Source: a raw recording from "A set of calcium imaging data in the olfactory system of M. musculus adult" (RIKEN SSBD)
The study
In vivo two-photon GCaMP imaging of the adult mouse olfactory system (sensory neuron cell bodies, their axon terminals in glomeruli, and mitral/tufted cell dendrites and cell bodies), comparing activity during nasal airflow and during odors at several dilutions.

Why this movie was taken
It is trial 1 at airflow rate 300 (probably mL/min) in field anterior4; the series repeats trials in this field at rates including 50, 100, 200 and 300, so that rates can be compared. It shows mitral/tufted cell dendrites in olfactory bulb glomeruli; the GCaMP variant is not recorded. Both panels show the same 509 x 509 µm field (1.99 µm per pixel). Left: fluorescence in gray, fixed contrast. Right: dF/F against the mean of 0-9 s; black no change, red +30%, yellow +80%, white +150% or more, blue -25%, cyan -50%. 104 frames, 0.429 s apart, 0.0 to 44.2 s, 3-frame running mean. Stimulus times are not recorded; onset near 13 s is only inferred from sampled trials of the series, and the end is unknown. No motion or bleaching correction; single sniffs cannot be resolved and fast flicker may be aliasing.

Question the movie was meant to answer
Does the calcium signal in mitral/tufted dendrites change during nasal airflow at this rate, and if so where, when and in which direction?

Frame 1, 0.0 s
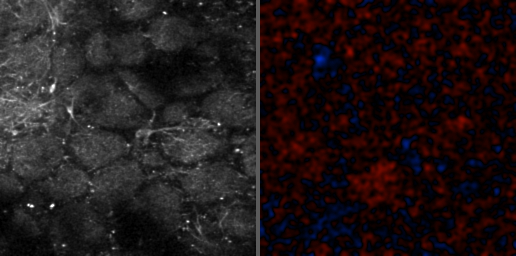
Each rounded territory is a glomerulus, where axons of sensory neurons expressing one odorant receptor excite the apical dendritic tufts of mitral and tufted cells. GCaMP in these tufts reports calcium entering through synaptic receptors and voltage-gated channels during depolarization and spiking. The tufts fill the glomeruli with fine-grained fluorescence. The dark seams between them probably hold unlabelled juxtaglomerular cells, glia and vessels, while bright branching processes, such as those running from a compact body at a central glomerulus's edge, are probably dendritic trunks and perhaps an external tufted cell.

Airflow can drive this circuit without odor: in other work, many olfactory sensory neurons respond to mechanical pressure as well as odorants. Periglomerular and granule cell inhibition can then shape or reverse the output, so dendritic calcium could rise or fall. The trial tests which occurs in each glomerulus.

Now, before the inferred onset, most glomeruli sit near their 0–9 s mean, with only speckled noise. One small glomerulus beside the upper fibre bundle is clearly below its mean, so it must be brighter later in the baseline, and one lower-central glomerulus is slightly above. This hints at glomerulus-specific spontaneous or breathing-related activity, though a single frame cannot separate these from drift.

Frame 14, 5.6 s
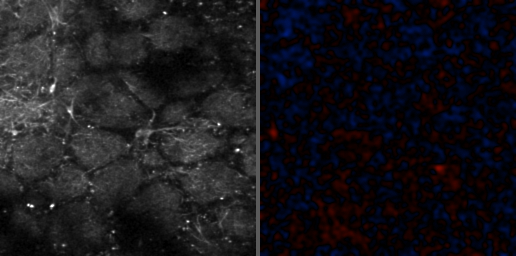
The mitral/tufted dendrites are still in their resting state, and their calcium wanders weakly, glomerulus by glomerulus, with no coordinated response. The lower-central glomerulus that started slightly high is back at its mean within about 2 s, and the small upper one that started low also recovers. Meanwhile part of the lower-right glomerulus falls to roughly 10–15% below its mean near 3.9 s, then returns by 5.6 s with a small bright focus at its edge.

Because these excursions occur in different glomeruli at different times, they probably reflect local variation in sensory input and periglomerular inhibition rather than one bulb-wide drive. The dip could be inhibition, a pause in spontaneous firing, or aliased breathing-linked activity. The faint shift of the whole field, from about 2% above to just below its mean, looks more like bleaching or slow drift than calcium. This resting variability is the yardstick for any airflow response.

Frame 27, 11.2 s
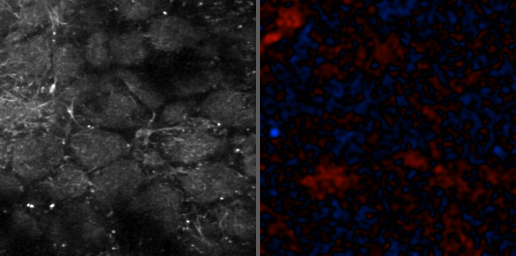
Individual glomeruli now take turns being active while the bulb as a whole stays at rest. The small glomerulus beside the upper fibre bundle, low at the start, rises from about 6.4 s and fades by about 10.3 s. In the lower-right glomerulus that dipped earlier, calcium spreads from a focus across most of the tuft by 8.6–9.4 s, then weakens. By 11.2 s a lower-left glomerulus and patches near the upper-left corner are rising, all by less than about 30%.

Rises lasting seconds and filling a glomerulus suggest that sister mitral/tufted cells fire together. In other work, shared sensory input, glutamate spillover and gap junctions couple their tufts; here that is a guess. The staggered timing argues against one common airflow drive, though onset is only inferred.

One compact spot near the left edge goes from above to below its mean and stays low; it could be a neurite falling quiet or slipping out of focus.

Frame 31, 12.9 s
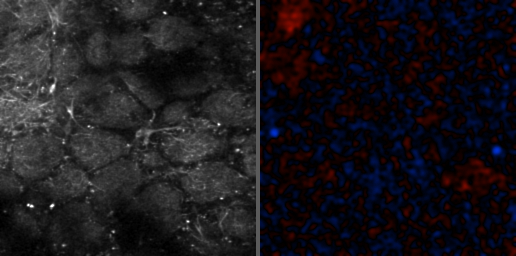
The mitral/tufted tufts are still in spontaneous activity, now with more overlap between glomeruli: near 12.0 s the lower-left, lower-right, upper-left-corner and a small territory just below the branching cell body are all raised at once, by about 20% in the upper-left corner and 5–10% elsewhere. This softens the earlier "taking turns" picture; a shared influence such as breathing or brain state may partly align them.

Their time courses still differ. Calcium in the lower-left glomerulus peaks at about 11.6–12.0 s and is nearly back to its mean by 12.9 s, and the small territory below the branching cell fades too. The upper-left-corner tuft stays highest, while the lower-right one remains weakly active. The quick falls probably reflect firing ending and calcium being cleared, perhaps helped by periglomerular inhibition, though smoothing blurs the kinetics.

A second bright punctum, near the right edge, drops below its mean; focus drift is as plausible as silencing. No bulb-wide airflow response is visible yet.

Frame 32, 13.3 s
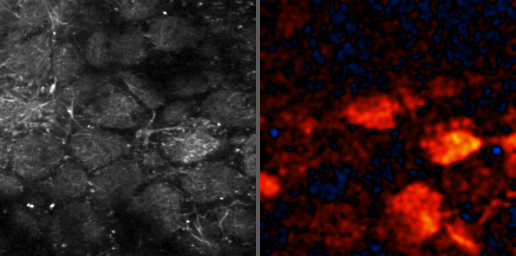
Mitral/tufted tufts in a subset of glomeruli are now strongly excited together, probably the start of the airflow response. Within one frame, the large glomerulus beside the branching cell body rises to roughly 45–60% above its mean, and an upper-central one, a lower-central one (not the one raised at 0 s), and others at the left and right edges rise by about 20–35%. Neurites near the lower-right corner join them. Such synchrony and size far exceed the resting fluctuations, and the 3-frame smoothing probably understates the jump.

Calcium stops sharply at glomerular borders while neighbours barely change, which argues against tissue movement and fits receptor-specific input. Yet every early responder lies in the middle or lower rows and the top rows are flat. If each frame is scanned from the top down, the upper glomeruli were sampled just before the response began, so their silence need not mean weaker input. Neighbours within the same rows do differ: the left-side tufts and the glomerulus just below the upper-central one rise by less than 10%, which points to real differences in strength or latency. Patchiness within the strongest tuft suggests that its dendrites are unequally recruited. The branching cell body itself shows no clear rise.

The spontaneously active upper-left-corner tuft weakens, and part of the lower-left glomerulus dips slightly. Lateral inhibition is possible, but their activity was already fading.

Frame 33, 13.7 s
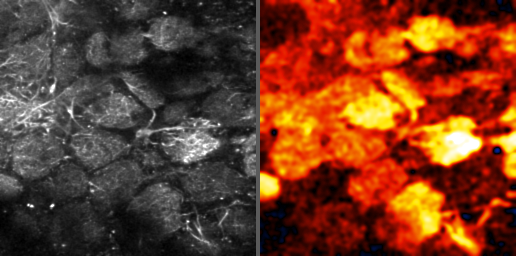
The airflow response has become widespread: within 0.4 s, mitral/tufted tufts in most glomeruli are excited. The early responders keep climbing, with the glomerulus beside the branching cell body reaching about 140% above its mean and the upper-central one about 90%. The upper-row glomeruli go from their means to roughly 50–80% above, and the left-side glomeruli rise about 50–60%. The neurite linking the branching cell to the elongated tuft above it also brightens.

The lag of the upper row cannot be read as slower sensory drive, because top-to-bottom scanning would make upper glomeruli appear later by itself. Lags within the same rows are more telling: the left-side tufts and the one below the upper-central glomerulus have reached a smaller share of their climb than the strong tuft beside the branching cell, so weaker or slower input there is probable, perhaps with recruitment through external tufted cells. "Only some sensory neuron types" would now be too narrow; glomeruli differ more in strength and, locally, in latency.

Selectivity persists, since the lower-left glomerulus and upper-left corner stay within about 10% of their means. Some of the diffuse rise between glomeruli may be out-of-focus dendrites. No clear suppression appears.

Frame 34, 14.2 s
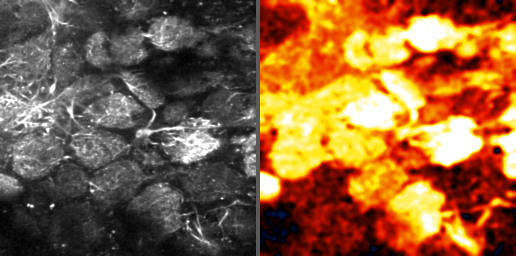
The mitral/tufted tufts are still being driven hard: calcium keeps climbing in nearly every glomerulus that had already responded, with no sign of a peak. The bright upper-row glomerulus, the upper-central one and the one beside the branching cell now reach about 150% or more, where the display saturates and hides further growth. Left-side tufts reach about 100%.

The branching cell body, which showed no clear rise at 13.3 s, is now plainly active, together with its processes toward the strong glomerulus and the elongated tuft. Calcium rising in the tuft before the soma fits synaptic excitation there that then fires the cell, although a soma's larger volume also slows its signal. Processes toward two glomeruli would be unusual for a mitral/tufted cell, whose apical dendrite normally arborizes in a single one (PMC2727791), so overlapping neurites are possible.

The glomerulus right of the lower-central one (the lower-right tuft that was spontaneously active before onset), most lower-left ones and the upper-left corner gain only about 10–20%, some of it perhaps scattered light, and the lowest-left one does not rise at all. With strongly active neighbours, weak sensory input or local inhibition probably keeps them quiet.

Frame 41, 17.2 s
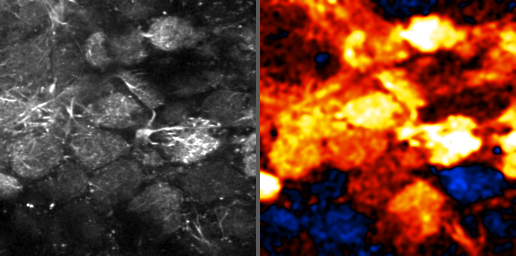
The mitral/tufted response peaks at about 14.6–15.0 s and then splits into glomeruli that stay excited, glomeruli that decay and glomeruli that become suppressed. The tufts beside the branching cell, in the bright upper row and at the left edge remain near 140% or more at 17.2 s, and the branching soma stays active. The lower-central and left-side tufts fall to about 50–65%, while those left of the upper fibre bundle return almost to baseline. The upper-left-corner tuft is late, climbing to about 30% until 16.3 s while its neighbours decay. Sensory adaptation, growing inhibition or weaker airflow could each explain the decay, since the stimulus end is unknown.

Suppression is now clear. The lowest-left glomerulus, never excited, dips first, from 14.6 s, and the one beside it follows by 15.4 s. In the spontaneously active glomerulus right of the lower-central one, calcium drops near its strongly excited neighbour at about 15 s, then across the whole tuft by 16.3 s, to about 10–15% below its mean. Beginning while neighbours are at their peak, this fits lateral inhibition silencing spontaneous firing. However, in other work suppressed mitral/tufted calcium nearly always came with reduced glutamate input (PMC8059884) and strong lateral inhibition was scarce (PMC6367436), so lost tonic sensory drive is at least as plausible. Scattered light from excited tufts may hide an earlier onset. The sharp borders argue against bleaching.

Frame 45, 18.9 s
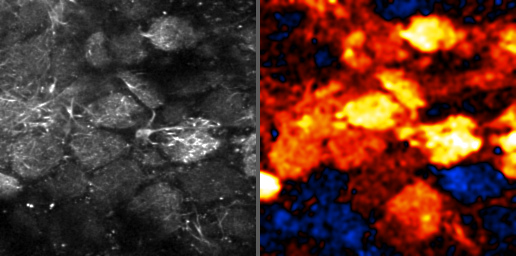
The mitral/tufted tufts are now losing calcium across most excited glomeruli, at rates that differ between them. The left-side tufts hold at about 60–70% until 18.4 s, with a small rise near 17.6 s, then drop to about 45% above their mean by 18.9 s. The lower-central tuft and those in the upper row weaken too. The upper-central tuft stays near 100%, and the left-edge one is still saturated.

The late, shared drop could mean that airflow has ended or weakened, but a breathing-linked fluctuation or growing inhibition would look similar, so one frame cannot decide. Slow tufts may still receive sensory drive, or may simply carry a larger calcium load that takes longer to clear.

The branching soma and its neurites fade faster than the strong tuft beside it, suggesting that its firing slows while synaptic input to the glomerulus persists.

Suppression holds at about 15% right of the lower-central glomerulus and spreads slightly in the lower-left territories, so inhibition, or the loss of tonic input, has not yet faded with the excitation.

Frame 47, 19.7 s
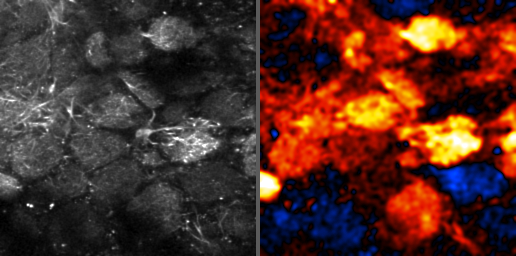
The mitral/tufted tufts keep losing calcium over three successive frames, so the drop at 18.9 s was not a one-frame fluctuation. It now includes the upper-central tuft, which falls from about 100% to 70% above its mean, and the elongated tuft. The glomerulus just below the upper-central one drops fastest, from about 35% to near 15%. The brightest upper-row, left-edge and branching-cell tufts barely change, although saturation could hide part of the left-edge decline. Fading sensory drive with different decay rates would explain this, as would adaptation or inhibition specific to each glomerulus.

A small territory just below the branching soma does the opposite, rising from about 20% to 35%, well above its resting rises of about 10%. It may be released from inhibition as its neighbours quieten, or receive its own delayed sensory drive.

Suppression right of the lower-central glomerulus holds and becomes more uniform, so it outlasts the peak of excitation. The lower-left territories become patchier, perhaps starting to recover.

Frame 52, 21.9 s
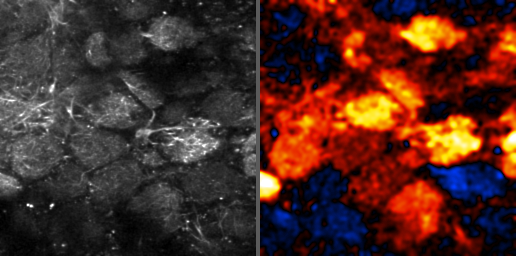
The decline reverses in part of the circuit, so mitral/tufted tufts are now being re-excited in some glomeruli while others keep losing calcium. The upper-central tuft dips to about 65% at 20.2 s, then recovers to about 80% above its mean by 21.5 s. The left-side tufts and the glomerulus just below the upper-central one also rise from about 20.2–20.6 s, and the latter is fading again by 21.9 s. The strong tuft beside the branching cell turns later, bottoming near 88% at 21.0 s and edging up by 21.9 s, while the bright upper-row tuft keeps falling to about 80%.

The loss from 18.9 s is therefore one phase of a slow waxing and waning, and a poor marker for the end of airflow. Tufts in the same scan rows turn at different times, so the drive or inhibition is probably glomerulus-specific. The upper-central dip and rebound recur at nearly the same time in three repeat trials, so they are probably locked to the stimulus rather than to free-running breathing, although an aliased rhythm in the airflow itself remains possible.

The territory below the branching soma falls to about 15% at 21.0 s and is back near 30% by 21.9 s, so it is active in pulses. Suppression persists right of the lower-central glomerulus and at lower left, and weak dips become more extensive around the upper fibre bundle.

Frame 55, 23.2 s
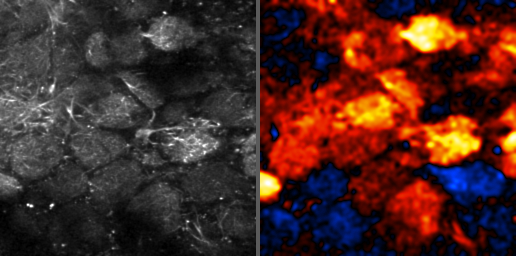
The mitral/tufted tufts are being modulated glomerulus by glomerulus rather than rising and falling together. The rebound in the upper-central tuft ends: its calcium slips from about 80% to 60% above its mean by 22.7 s and then levels off, while the left-side tufts sink along with it. The strong tuft beside the branching cell peaks about a second later, near 100% at 22.3 s, then falls to about 83%. The bright upper-row tuft is later still, strengthening from about 80% to 100%, and more at its centre, so its slow decline was not simple adaptation. Staggered trends under presumably the same airflow suggest locally shifting inhibition, or sensory inputs with different timing; aliased rhythms with different phases in each glomerulus could also look like this. The territory below the branching soma pulses again, to about 35% at 22.3 s.

In the lower-left glomeruli, suppression becomes more uniform and fills the upper territory by about 22.3–22.7 s, so the recovery I suggested at 19.7 s has not followed. Calcium also stays low right of the lower-central glomerulus. Suppression persisting as several excited tufts weaken suggests a sustained inhibitory drive or reduced tonic input, though slow drift could deepen the weaker dips.

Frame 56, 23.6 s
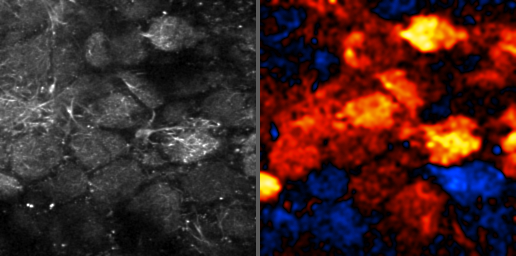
The mitral/tufted tufts now lose calcium in all the main excited glomeruli at once, unlike the staggered ups and downs before. The upper-central tuft falls from about 60% to 50% above its mean, the bright upper-row one from about 100% to 88%, and the left-edge one from about 125% to 105%. In the lower-central one, much of the tuft slips from about 30% to nearer 20%, while a brighter strip along its edge stays more active, so its dendrites are not quieting equally. The neurites near the lower-right corner fade alongside it, and the strong tuft beside the branching cell weakens mainly along its upper margin.

This shared decline probably reflects weakening sensory drive or a breathing-linked trough. After the rebound at 20.6–21.5 s, a single step cannot mark the end of airflow.

Suppression right of the lower-central glomerulus deepens slightly, to about 15–20% across the tuft, while the lower-left territories stay low. The suppressed tufts therefore show no release as their excited neighbours weaken, consistent with inhibition or lost tonic input that outlasts moment-to-moment changes in excitation.

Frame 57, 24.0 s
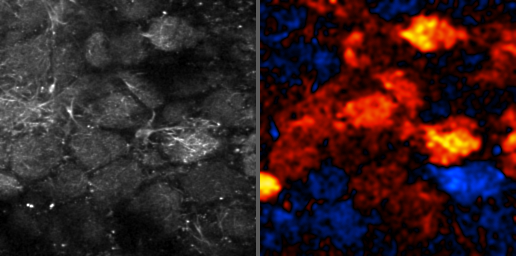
Mitral/tufted tufts are now losing calcium together across nearly all excited glomeruli, a broader and faster fall than the one at 23.6 s. In one frame the upper-central tuft drops from roughly 50% to 35% above its mean. The elongated tuft, the small upper-row tuft and the left-side tufts weaken too, while the glomerulus just below the upper-central one nears baseline. The bright upper-row tuft falls most, from about 88% to 57%, and the strong tuft beside the branching cell from about 77% to 63%.

Glomeruli that recently followed opposite trends now decline at once, so a shared loss of sensory drive is probable: airflow ending or weakening, or a breathing-linked trough. Firing probably slows while residual calcium clears, leaving the strongest tufts active longest.

The suppressed tuft right of the lower-central glomerulus barely changes, which argues against uniform dimming. Weak dips around the upper fibre bundle merge slightly, so inhibition, or lost tonic input, shows no release yet.

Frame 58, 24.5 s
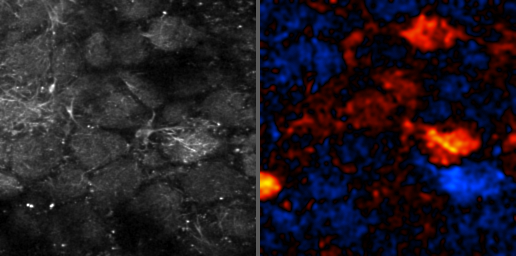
The mitral/tufted tufts now lose calcium steeply across all excited glomeruli, extending and accelerating the fall at 24.0 s. In one frame the upper-central tuft drops from about 35% to 10% above its mean, the bright upper-row tuft roughly halves, and the left-side and lower-central tufts come close to baseline. The strong tuft beside the branching cell and the left-edge one also fall but stay clearly raised, at about 45% and 70%, so the largest responses are the last to clear. Such a rapid, shared collapse makes the end of airflow the likeliest cause, although a deep breathing-linked trough is still possible.

The glomerulus just below the upper-central one slips slightly under its mean, and dips deepen around the upper fibre bundle, perhaps as suppression outlasts fading excitation. The lower-left territories instead become patchier and slightly less suppressed, a possible first release. The tuft right of the lower-central glomerulus stays about 20% low. These opposite changes argue against uniform dimming.

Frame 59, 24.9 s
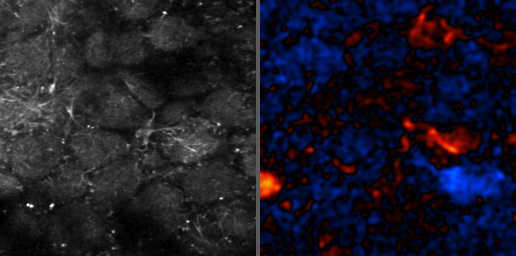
Mitral/tufted tufts continue their shared collapse, and calcium now survives mainly in the most strongly driven glomeruli and along thicker processes. The upper-central and elongated tufts are almost at baseline, and the centre of the upper-row tuft empties, leaving a raised rim and short neurites. In the strong tuft beside the branching cell, the fine neuropil dims sharply while an oblique dendritic trunk stays bright, as do parts of the branching soma and its upper process. Thick dendrites and somata usually clear calcium more slowly than fine branches, so this probably reflects residual calcium more than continued firing, although slight tissue movement can also create thin bright edges. The left-edge tuft falls more slowly than the rest, from about 70% to 55%, as expected from its larger calcium load.

A second step this steep, with no rebound, strengthens the case that airflow has ended. Suppression right of the lower-central glomerulus persists, and weak dips spread between glomeruli, perhaps lingering inhibition, or drift unmasked as scattered light fades. The lower-left territories stay patchily low, so their release remains unproven.

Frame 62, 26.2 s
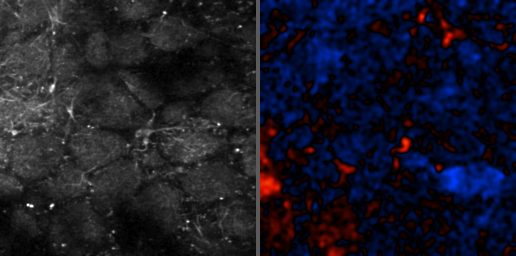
The mitral/tufted tufts finish returning to rest, and the two lowest-left glomeruli swing from suppression to mild activation. The tuft beside the branching cell loses its remaining diffuse calcium by 25.3 s, and its bright trunk fades to near baseline by 26.2 s, as expected for residual calcium clearing last from a thick dendrite. The left-edge tuft declines more slowly. With no rebound for more than a second, the end of airflow is now the best reading.

At lower left, calcium climbs steadily, crossing its mean at about 25.3–25.7 s and reaching roughly 5–10% above it across two territories, so the release I called unproven now looks real. Neither rose above about 4% before airflow, and both make the same switch at this time in three repeat trials, so resumed spontaneous activity is a poor explanation. Rebound firing after inhibition, or sensory input returning or triggered when airflow stops, would fit better.

The tuft right of the lower-central glomerulus remains about 15% low, so inhibition or lost tonic input recovers at different rates. The hooked process at the branching soma stays bright while the trunk fades; together with thin lines left in the upper-row tuft, this may be slight tissue displacement of about half a micrometre rather than calcium.

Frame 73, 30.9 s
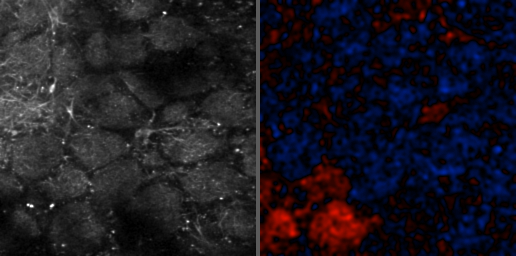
The airflow-driven excitation has gone, and mitral/tufted tufts that were suppressed or silent during it now recover or become active. The tuft right of the lower-central glomerulus regains its calcium gradually, from about 15% below its mean to within 5% of it by 30.0 s, several seconds after its neighbours stopped responding. That delay suggests slowly fading inhibition or slowly returning tonic input.

At lower left, the two glomeruli that had been suppressed keep climbing to about 20%, and a third just above joins from 27.9 s, fills by 29.2 s and weakens by 30.9 s. Their staggered, whole-tuft rises respect glomerular borders. In the repeat trials the first two rise again after airflow in the same way, so theirs is probably an off-response, through post-inhibitory rebound or returning sensory input; lasting over 4 s makes brief rebound firing alone unlikely. The third was already spontaneously active before airflow and varies between repeats, so resumed spontaneous activity suits it better. A small glomerulus above and right of the branching soma also rises weakly from about 28–29 s.

The left-edge tuft and the hooked process fade gradually; slow calcium clearance is therefore as plausible for the latter as the displacement I suggested.

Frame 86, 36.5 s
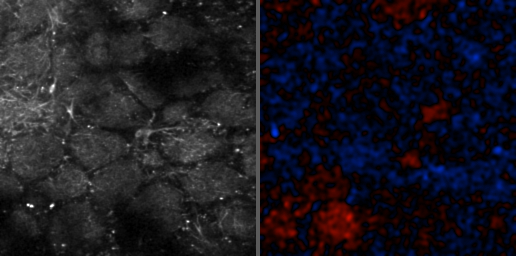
The mitral/tufted tufts are back in glomerulus-by-glomerulus spontaneous activity, with no further airflow response. The clearest event is in the third lower-left glomerulus: its calcium falls to baseline by 31.8 s, starts rising again around 33.5 s, fills the tuft by 34.8 s and weakens by 36.5 s. This second whole-tuft rise, about 4–5 s after the first, weakens a single post-inhibitory rebound as its explanation and favours intermittent sensory or network drive shared by sister cells. The two glomeruli below it stay raised throughout and decline only slowly, so the drive differs even between neighbours.

The small glomerulus above and right of the branching soma remains weakly active, and the territory below that soma rises slightly at 36.5 s. The lower-right tuft, the same one that was suppressed during airflow, dips again in part to about 15% below its mean at 32.6–34.8 s, then recovers, much as it did before airflow. Local dips therefore need no stimulus, although the suppression during airflow was longer and covered the whole tuft. The spot near the left edge darkens again, which could be focus drift.

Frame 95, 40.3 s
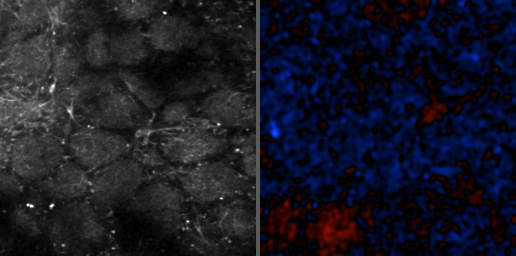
Mitral/tufted tufts are still in spontaneous activity, and one small glomerulus now fires in pulses. The territory below the branching soma rises to nearly 20% above its mean at 36.9 s, nearly empties by 37.8 s, partly refills by 38.6–39.1 s and is at baseline by 40.3 s. It can therefore pulse without airflow, though at about half the size of its rises at 19.7 and 22.3 s, so stimulus-linked drive or release from inhibition may have enlarged those.

The third lower-left glomerulus fades by 37.8 s, is weakly re-excited at 38.6–39.1 s, mainly on its right side, then falls quiet. Two separate glomeruli brightening together hints at a shared breathing or brain-state influence, though two coincidences are weak evidence and the rhythm may be aliased.

The two glomeruli below it stay active but decline slowly, and the one above and right of the soma shrinks. The weak, field-wide slide below the mean looks more like bleaching or drift than inhibition.

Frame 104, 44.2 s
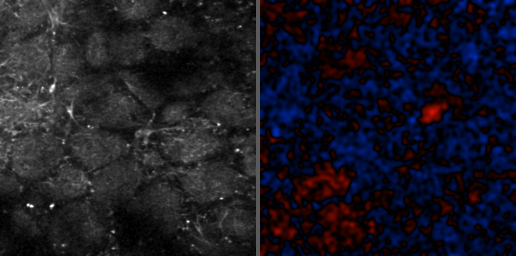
The mitral/tufted tufts end the trial in spontaneous activity, with separate glomeruli following their own time courses. The territory below the branching soma pulses again, peaking near 41.6 s and nearly gone by 42.9 s. The third lower-left glomerulus is only faintly patchy then, and fills by 43.8–44.2 s. This mismatch weakens the shared influence I suggested at 40.3 s. That glomerulus's repeated rises, about 4–5 s apart, favour intermittent input or local network bursting, though slow sampling may alias a faster rhythm.

Calcium in the small glomerulus above and right of the soma climbs from 42.1 s to about 20% above its mean. The two lowest glomeruli on the left have declined to about 5% and become patchier. A bright rim beside the dark left-edge spot points to slight displacement, not silencing.

Overall, airflow probably excited most glomeruli from 13.3 s to about 24–25 s and suppressed a few; this later activity is weaker and unsynchronized.

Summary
Mitral/tufted dendrites collect sensory-axon input in glomeruli, while local interneurons can inhibit them; GCaMP reports the resulting dendritic calcium. From 0 to 12.9 s, individual glomeruli showed weak whole-tuft rises and dips, mostly under 30%. At 13.3 s, several tufts were excited together, and by 13.7 s most had joined, at different strengths; part of their apparent lag follows the line-by-line scan. The response peaked near 14.6–15.0 s, with several tufts at or above the 150% display limit. It then diverged: some tufts decayed, and others waxed and waned out of step between 20 and 23.2 s. The lower-right tuft, right of the lower-central glomerulus and spontaneously active beforehand, fell about 15–20% below its mean, as lower-left territories also dipped. Excitation fell across glomeruli from 23.6 s and collapsed by 24.9 s, clearing last from the left-edge tuft and a thick dendritic trunk. The suppressed tuft was within 5% of its mean by about 30 s. The two lowest-left glomeruli swung from suppression to activity from 25.3 s, and weaker, unsynchronized activity continued elsewhere to 44.2 s.

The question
Yes: dendritic calcium changed strongly during the probable airflow period, mostly upward. Excitation filled most glomeruli from 13.3 to about 24–25 s, strongest beside the branching cell, in the upper row, upper-centrally and at the left edge (13.7 and 21.9 s frames). Suppression was clearest right of the lower-central glomerulus (21.9 and 24.9 s) and at lower left; weaker dips elsewhere could include drift. Three repeat trials at this rate show the same onset, peak near 14.6 s and collapse near 24 s, so the response is reliable and probably stimulus-locked. In single comparison trials, late excitation was weaker at 200 and gone by about 18 s at 50, which hints that rate sets how long excitation lasts. Stimulus times are unrecorded, and nothing here separates pressure from trace odor or breathing changes.

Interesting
1. One spontaneously active glomerulus is suppressed beside strongly excited neighbours, and stays low for about 5 s after they quieten. It dips in all four trials at this rate, so the suppression is well supported; its cause is not. Lateral inhibition is possible, but in other work suppressed mitral/tufted calcium nearly always accompanied reduced glutamate input (PMC8059884), favouring lost tonic drive. Imaging glutamate and mitral/tufted calcium together, then blocking GABA receptors locally, would separate them.

2. The two lowest-left glomeruli go from suppressed to active after the collapse. I favour an off-response, because neither rose above about 4% before airflow and both switch at the same time in every repeat at this rate. In the trial at rate 50, one stays suppressed until about 24 s although excitation ended near 17–18 s, so it probably follows the stimulus rather than its excited neighbours. The glomerulus just above them fills repeatedly about 4–5 s apart and varies between trials, which fits spontaneous bursting. Recorded valve times and respiration monitoring would test this.

3. Tufts under the same airflow diverge: near 21–23 s the upper-central one rebounds first, the tuft beside the branching cell about 1 s later and the upper-row one last. This sequence broadly recurs in the repeats, so it is probably stimulus-locked; local inhibition, input timing or an aliased airflow rhythm could explain it. Faster dual-colour imaging of axon terminals and tufts could locate its origin.

